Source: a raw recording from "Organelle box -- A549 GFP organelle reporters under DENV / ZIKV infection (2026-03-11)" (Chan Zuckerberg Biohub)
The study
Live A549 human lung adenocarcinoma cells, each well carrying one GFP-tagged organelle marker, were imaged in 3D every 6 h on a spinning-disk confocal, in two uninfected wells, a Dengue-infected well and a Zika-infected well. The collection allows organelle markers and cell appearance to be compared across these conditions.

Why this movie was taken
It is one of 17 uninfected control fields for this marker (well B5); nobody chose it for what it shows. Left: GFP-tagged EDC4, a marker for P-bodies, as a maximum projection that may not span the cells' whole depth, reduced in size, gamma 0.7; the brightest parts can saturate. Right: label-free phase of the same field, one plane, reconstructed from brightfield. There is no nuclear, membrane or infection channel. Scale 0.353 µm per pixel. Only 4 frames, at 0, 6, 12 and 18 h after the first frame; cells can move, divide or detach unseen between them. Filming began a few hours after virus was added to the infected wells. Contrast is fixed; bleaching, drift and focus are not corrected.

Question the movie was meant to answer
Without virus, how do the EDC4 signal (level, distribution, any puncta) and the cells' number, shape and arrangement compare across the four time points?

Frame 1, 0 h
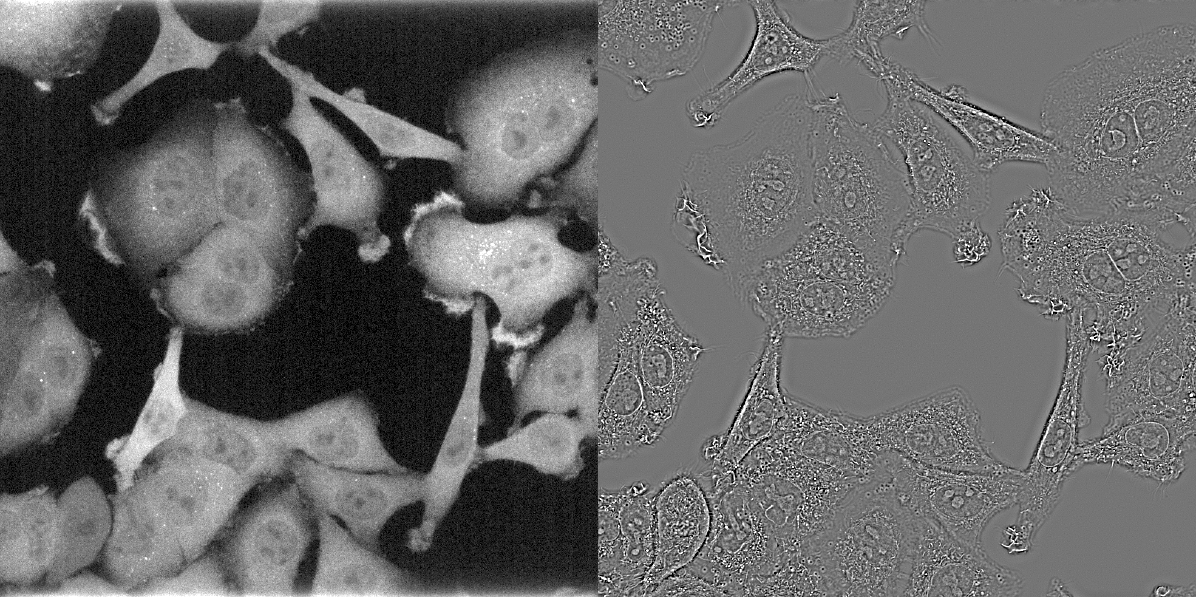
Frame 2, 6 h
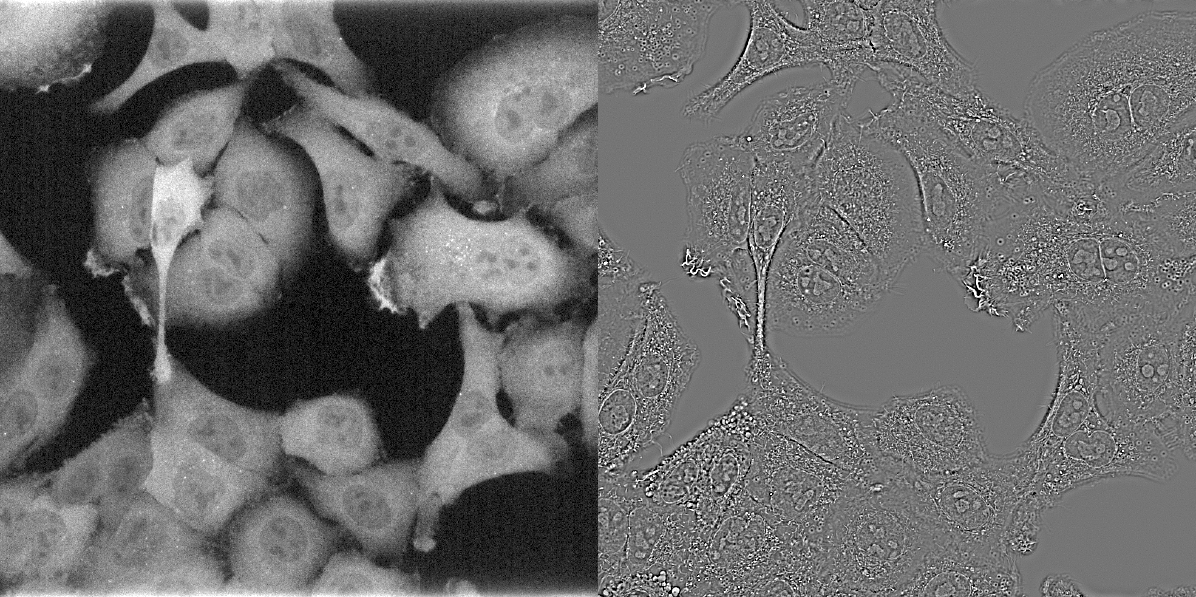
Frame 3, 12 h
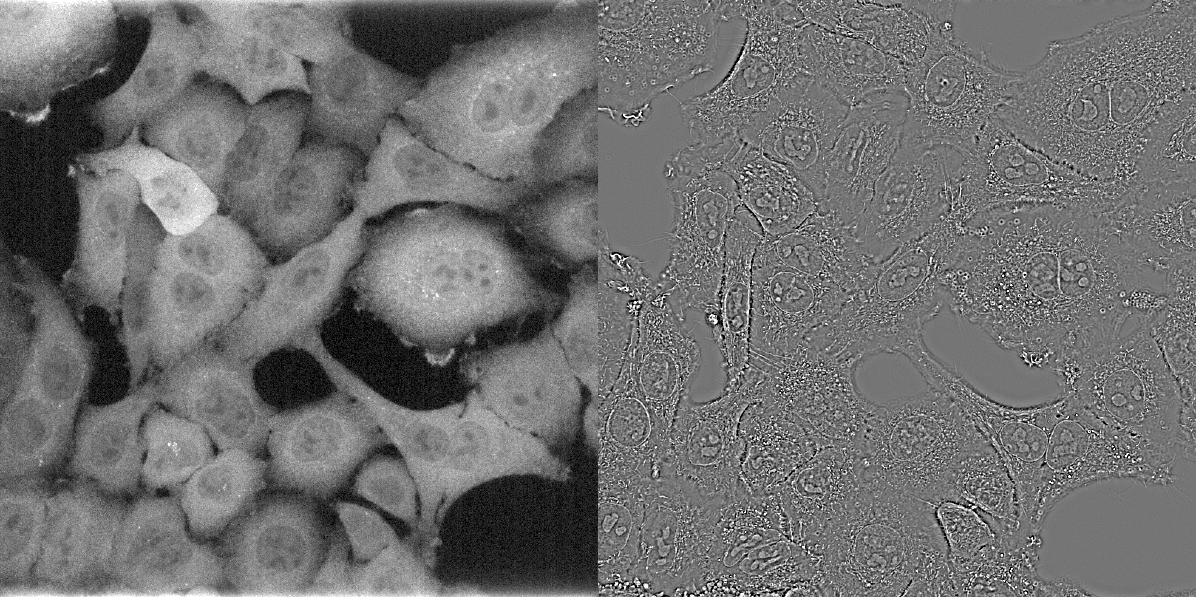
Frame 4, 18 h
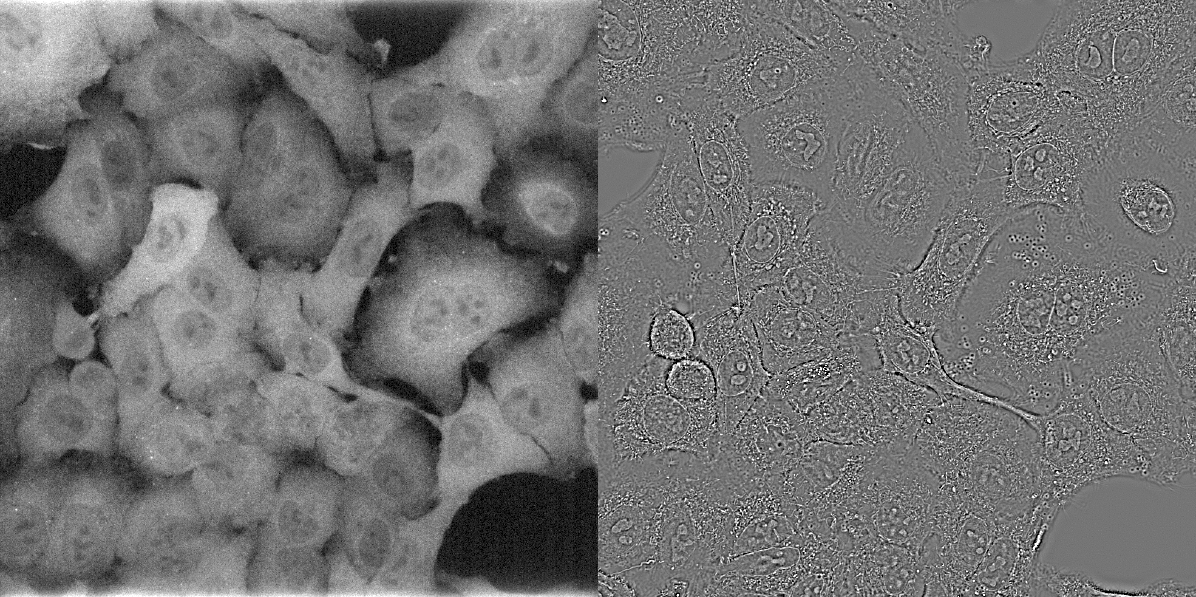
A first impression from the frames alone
Presumed sister cells separated by a border at 12 h seem to share one outline at 18 h. At 12 h two low-EDC4 cells, each with its own nucleus, meet at a visible border. At 18 h a large, flat, low-EDC4 cell at that site has one smooth outline. It appears to contain two nucleus-like regions, the second of them faint, with no clear border between. If these are the same cells, late regression of cytokinesis is possible, and it could explain how the binucleate-looking cells elsewhere in this field arise. Overlapping thin sisters, or one cell leaving and the other spreading, would look similar. The frames show the outlines; identity and regression are inference.

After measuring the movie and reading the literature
Two neighbouring cells appear to become one
In an uninfected culture of human lung cancer cells, one pair of touching cells with one nucleus each at 12 h is replaced at 18 h by a single smooth outline holding two nuclei, which may be a cell division that came undone, although a border too faint to see cannot be excluded.

One pair of cells in this movie appears to become one; whether it did cannot be proved from these files. The tests that would decide it (membrane marker, single z-planes, exchange of contents, frames minutes apart) cannot be run here, and the control test I could run came out only partly in favour.

Seen: at 12 h two thin, low-EDC4 cells meet in the upper island. A deep notch separates their upper halves in GFP, and a phase line continues between their nuclei. At 18 h the notch is filled and one convex outline holds two nuclei, the second distinct in phase. The left nucleus, with its long oblique nucleoli, is re-found about 7 px away (r = 0.51 against a 99th percentile of 0.18). Area went from 1920 to 2140 um2 and summed GFP rose 5%. One cell leaving is therefore very unlikely.

Untested: that the cytoplasms joined, that the cells were sisters, and any cause. In a wide window, valleys between the nuclei fell from 39% of scan lines to 3%, below all six pairs judged separate. In a narrow window two of those six separate pairs score zero, below the candidate's 9%. A real border can thus be invisible in GFP, and a maximum projection with one phase plane could by itself have hidden one between apposed or overlapping cells. The lower border was already weak at 12 h. Sisterhood rests on one cell at the site at 6 h with a nucleus lacking clear nucleoli; the pair's summed GFP exceeds that cell's by 29%, so conservation does not support it.

A second pair, one of five other movies and in the same well, shows a cleft at 6-12 h and little at 18 h. It is weaker: little cleft at 0 h too, a narrow-window score still 21% at 18 h, and a thin phase line between the nuclei. Four other movies showed none by eye.

Best reading: late or incomplete cytokinesis that regressed, about 50%; hidden border about 35%; transient cleft in a binucleate cell about 10%.

The biology is known. In RPE-1 and LC-HK2 lung-cancer cells given chrysotile, about 20% of mitotic cells regressed after 4-16 h in cytokinesis (PMC4891019); human hepatocytes become binucleate by late regression (PMC11090133). What is left as new is at most one possible case in untreated A549. The record reports nothing of the kind. The archive's 3D phase volumes and predicted membrane channel are the next check.

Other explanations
Two cells still separate but tightly apposed or overlapping, border lost in the maximum projection and missed by the single phase plane: about 35%. For: 2 of 6 separate pairs have narrow-window scores of 0.00, below the candidate's 0.09; the field is more crowded at 18 h. Against: in the wide window the candidate is below all six; the notch is filled, the outline convex, and the summed area did not fall. Spreading could offset overlap, so area is weak evidence.
A cell already binucleate, with a transient cleft at 12 h: about 10%. For: lower GFP border absent at 12 h; the second pair shows little cleft at 0 h, a clear one at 6-12 h, little at 18 h. Against: the phase line runs along most of the interface at 12 h and only one nucleus is seen there at 6 h.
Fusion of unrelated neighbours: about 3%; nothing specific favours it.
One cell left and the other spread: about 2%; both nuclei remain.

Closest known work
Nearest, PMC4891019 (opened, passages): time-lapse of RPE-1 and the lung-cancer line LC-HK2 with chrysotile; around 20% of mitotic cells regressed into one cell with more than one nucleus after 4-16 h in cytokinesis, some after the bridge seemed resolved. Same: late merging of daughters over hours. Differs: asbestos-treated, other lines, events filmed. Left as new here: at most one possible case in untreated A549.
PMC11090133 (opened, passages): human hepatocyte organoids; furrows regress late and 5-8% of M phases give binucleates. Differs: regression during late M phase, tissue-programmed, membrane marker.
PMC5438690 (opened, passages): tumour spheroids; daughters fail to separate, giving binucleates, in about an hour in the example. Differs: 3D, early failure.
PMC12217976 (opened, passages): its introduction states that unresolved DNA in the division plane can cause furrow regression and binucleation.
PMC6199859 (abstract only): staurosporine-induced polyploid giant A549 cells.

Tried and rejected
Departure of one sister: rejected, both nuclei persist. Whole-frame registration: nonsensical shift, discarded. Valley score as a classifier: wide window separates candidate at 18 h from all six separate pairs, narrow window does not (2 of 6 score 0.00), so it is supporting evidence only. The 0.45 'binucleate' in a check was a misplaced scan line. Presumed mother's GFP (3277 at 6 h against 4237 for the pair, +29%): does not support lineage by conservation; her outline is ambiguous and the field mean rose only from 0.280 to 0.303. Viral link: not applicable, uninfected well.

